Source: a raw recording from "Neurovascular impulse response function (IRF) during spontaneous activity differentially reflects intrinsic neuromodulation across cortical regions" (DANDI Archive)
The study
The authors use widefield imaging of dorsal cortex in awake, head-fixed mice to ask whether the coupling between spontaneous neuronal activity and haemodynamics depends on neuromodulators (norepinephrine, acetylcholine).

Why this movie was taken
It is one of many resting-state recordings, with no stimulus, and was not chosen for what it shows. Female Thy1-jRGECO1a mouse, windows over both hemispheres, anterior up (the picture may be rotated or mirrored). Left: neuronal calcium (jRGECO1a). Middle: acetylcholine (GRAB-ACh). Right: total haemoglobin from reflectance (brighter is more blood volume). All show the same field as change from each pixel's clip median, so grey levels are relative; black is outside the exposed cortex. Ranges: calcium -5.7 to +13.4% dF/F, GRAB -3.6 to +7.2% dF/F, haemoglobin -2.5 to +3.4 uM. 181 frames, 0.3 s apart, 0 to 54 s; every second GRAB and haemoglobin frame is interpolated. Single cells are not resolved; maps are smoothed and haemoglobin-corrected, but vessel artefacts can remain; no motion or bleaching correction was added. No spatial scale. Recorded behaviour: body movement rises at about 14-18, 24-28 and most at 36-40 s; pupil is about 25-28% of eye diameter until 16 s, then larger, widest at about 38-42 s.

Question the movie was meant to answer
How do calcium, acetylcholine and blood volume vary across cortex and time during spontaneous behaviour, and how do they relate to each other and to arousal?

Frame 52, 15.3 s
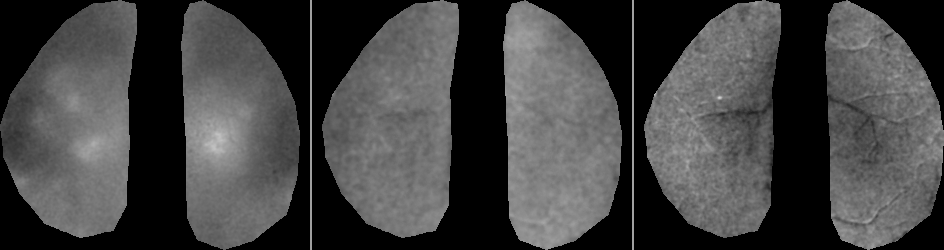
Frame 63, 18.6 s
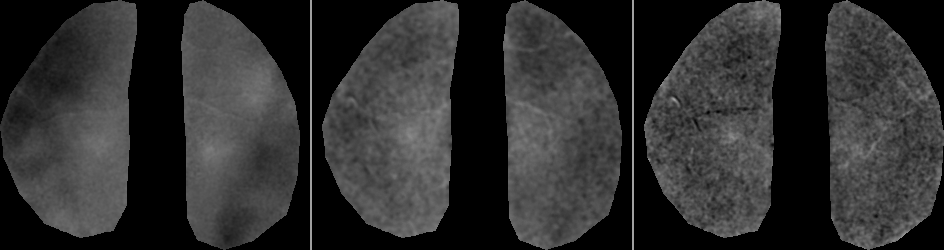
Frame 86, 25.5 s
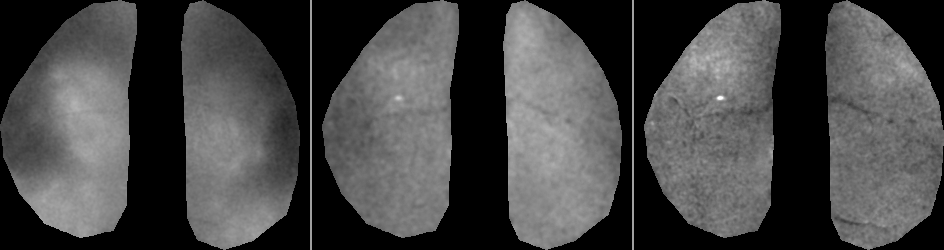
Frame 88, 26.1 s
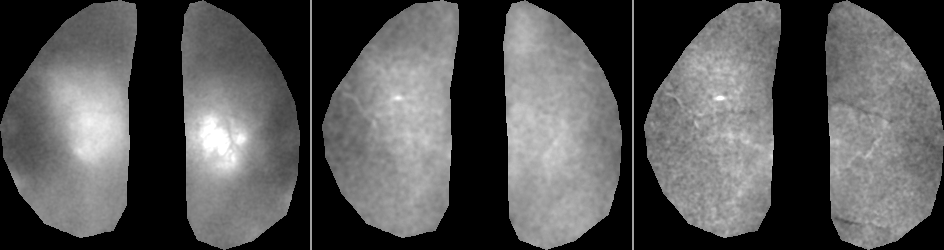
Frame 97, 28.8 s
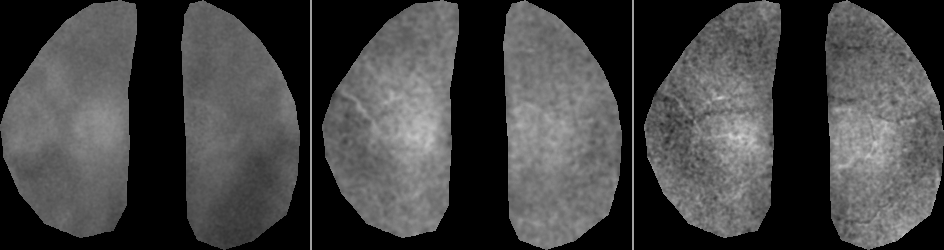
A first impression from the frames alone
Acetylcholine maps sometimes copy local calcium patches and troughs, but not the strongest limb burst. Seen: at 19.8 s GRAB-ACh is low laterally with an oblique border while medial cortex is spared, resembling the lateral calcium trough of 19.2-19.8 s. At 18.6 s its posterolateral low overlies the calcium trough there, and at 24.6 s a small anterolateral GRAB patch overlies the calcium focus. Blood volume is not shaped as clearly in these frames. The intense compact foci at 26.1 and 35.7 s leave no matching GRAB focus, which argues against simple jRGECO1a bleed-through. Established: basal forebrain release is usually described as broad, though its axons have some topography. Inference: acetylcholine might have a local component in low-to-moderate arousal, through presynaptic control of axons or local ChAT/VIP cells, that broad release hides during movement. Residual haemoglobin error is the main rival.

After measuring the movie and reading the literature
Acetylcholine maps faintly echo the calcium maps
In all four mice with an acetylcholine sensor, the acetylcholine picture carries a faint same-instant copy of the local calcium picture, equally strong at rest and during movement, which fits red calcium-sensor light leaking into the green channel better than local acetylcholine release, though no recording here could test the leak directly.

The tests that would settle the cause (mutant sensor or EGFP, jRGECO1a-only mouse, raw intensities, HbO and HbR apart) cannot be run on these movies. What follows separates what was measured from what is inferred.

Acetylcholine reaches cortex from basal forebrain axons, usually described as broad. The first reader saw its map copy local calcium patches at low-to-moderate arousal but not the strongest limb burst.

Measured. Three of the four named patches are clear in GRAB: 19.8 s (r 0.89; 0.91 after blood volume), 24.6 s and 9.0 s. Blood volume is raised in the same place at two of them, contrary to the note; the 18.6 s case is weak. Across the clip the copy is general: in 9 of 9 acetylcholine-sensor hemispheres, 4 of 4 mice, local GRAB follows local calcium in the same frame with gain 0.107-0.142 (23). Rest and movement agree in 10 of 10 hemispheres, including the norepinephrine mouse (33). The copy is local rather than bilateral, 8 of 8 (35), and is not made by display clipping (34), interpolation, averaging or median subtraction (33).

Its time course is close to instantaneous: the next-sample weight is 0.07-0.29 of the first, against 0.6 for an injected 0.6 s decay (34).

Inferred. This resembles jRGECO1a light excited at 470 nm, which the group's method paper estimates at 3-9% and leaves uncorrected (19, 24). That the same applies here is an assumption.

The reader's argument against bleed-through relied on interpolated frames (8). In adjacent real frames the right focus does brighten in GRAB, by about 0.5 and 0.8% relative to its hemisphere (28). But it brightens less than a linear leak predicts at 25.8 and 36.6 s (15); gain falls from 0.158 to 0.064 in bursts on the right, not on the left (34).

Other results against leak alone: the gain exceeds the published range; their 5% correction already overcorrected (24); a small positive tail appears in 9 of 9 ACh hemispheres (34); gain declines with amplitude in 3 of 9 (23); gain maps repeat only moderately; the single norepinephrine movie has a smaller gain and a broader kernel, so it is weak support for a sensor-independent leak (23, 34); and the 19.8 s trough is about 2.5 times deeper than predicted, perhaps a broad medial-to-lateral mode.

Blood-volume residue is present in GRAB too (10, 23), but lags calcium by about a second.

Verdict: copying partly confirmed; low-arousal local acetylcholine not supported; crosstalk most likely (about 65%), genuine local release about 12-15%. The new content is small: a measured caution for local Ca-GRAB comparisons. The source paper itself could not be read.

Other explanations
1. Haemoglobin residue as main cause of the fast copy: about 10%. It is present: HbT-GRAB local r 0.16-0.78 (10), fast coefficients +0.4 to +1.0 (23), and it contributes at 9.0 and 24.6 s. Against: HbT lags calcium by 0.9-1.5 s (10), fast r(Ca,HbT) is slightly negative in 10 of 10 hemispheres, copy survives HbT regression (23). HbO/HbR not separable, so not excluded.

2. Genuine local acetylcholine as main cause: about 15%. For: gain above calibrated crosstalk, small positive tail, weaker and differently shaped NE copy (one mouse), sublinear right focus, excess 19.8 s trough. Against: no rest/movement difference, kernel mostly one frame wide.

3. Shared noise or motion through the common reflectance correction: about 5%. Against: no sharp zero-lag Ca-HbT peak in ACh movies (10).

4. Autofluorescence or pH effect on GFP: untested, about 5%. pH, early deoxygenation or shallower blue sampling might explain the weak focus copy.

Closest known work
Nearest: PMC11177117 (opened, 16, 19, 20, 24). Same: jRGECO1a plus GRAB-ACh3.0, 470/565 nm excitation, 10 Hz, high Ca-ACh correlation, 3-9% jRGECO1a crosstalk estimated and uncorrected, EGFP or mutant sensor proposed as control. What is left as new: only the per-pixel size of the Ca-to-GRAB copy in these archived maps, its equality at rest and movement, and the warning about local maps.

PMC12119086 (opened at passages, 31). Same: artefactual GRAB signals including GRAB-ACh3.0. Differs: haemodynamic, not red-sensor leak.

PMC6181368 (opened at passages, 36): Thy1-jRGECO1a kinetics, and green fluorescence of immature jRGECO1a, another possible green contribution; no GRAB.

Lohani 2022, PMC10661869 (not readable, 25): title reports spatiotemporally heterogeneous cholinergic-cortical coordination; details unchecked. PMC11281783 (abstract, 29): cholinergic axons in visual cortex signal locomotion state. PMC13251989 (opening, 29): mentions rapid local cholinergic modulation.

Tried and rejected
Low-arousal gating: not supported, gains overlap in 10 of 10 hemispheres (33). Display clipping: gain unchanged without near-clipped blocks (34); in wholly unclipped frames 0.090-0.170. Block averaging, mean and median subtraction: would also act on time-mismatched pairs, which give -0.044 to +0.042 (33). Smoothing can blur patches but not align them in time. The authors' haemoglobin correction is upstream and could contribute. Interpolation: only real GRAB frames used. Bilateral symmetry: own calcium 0.097-0.140, mirror -0.003 to 0.035 (35). HbT as sole cause of the fast copy: not supported (23). Strictly linear leak at the right focus: not upheld (15, 34).

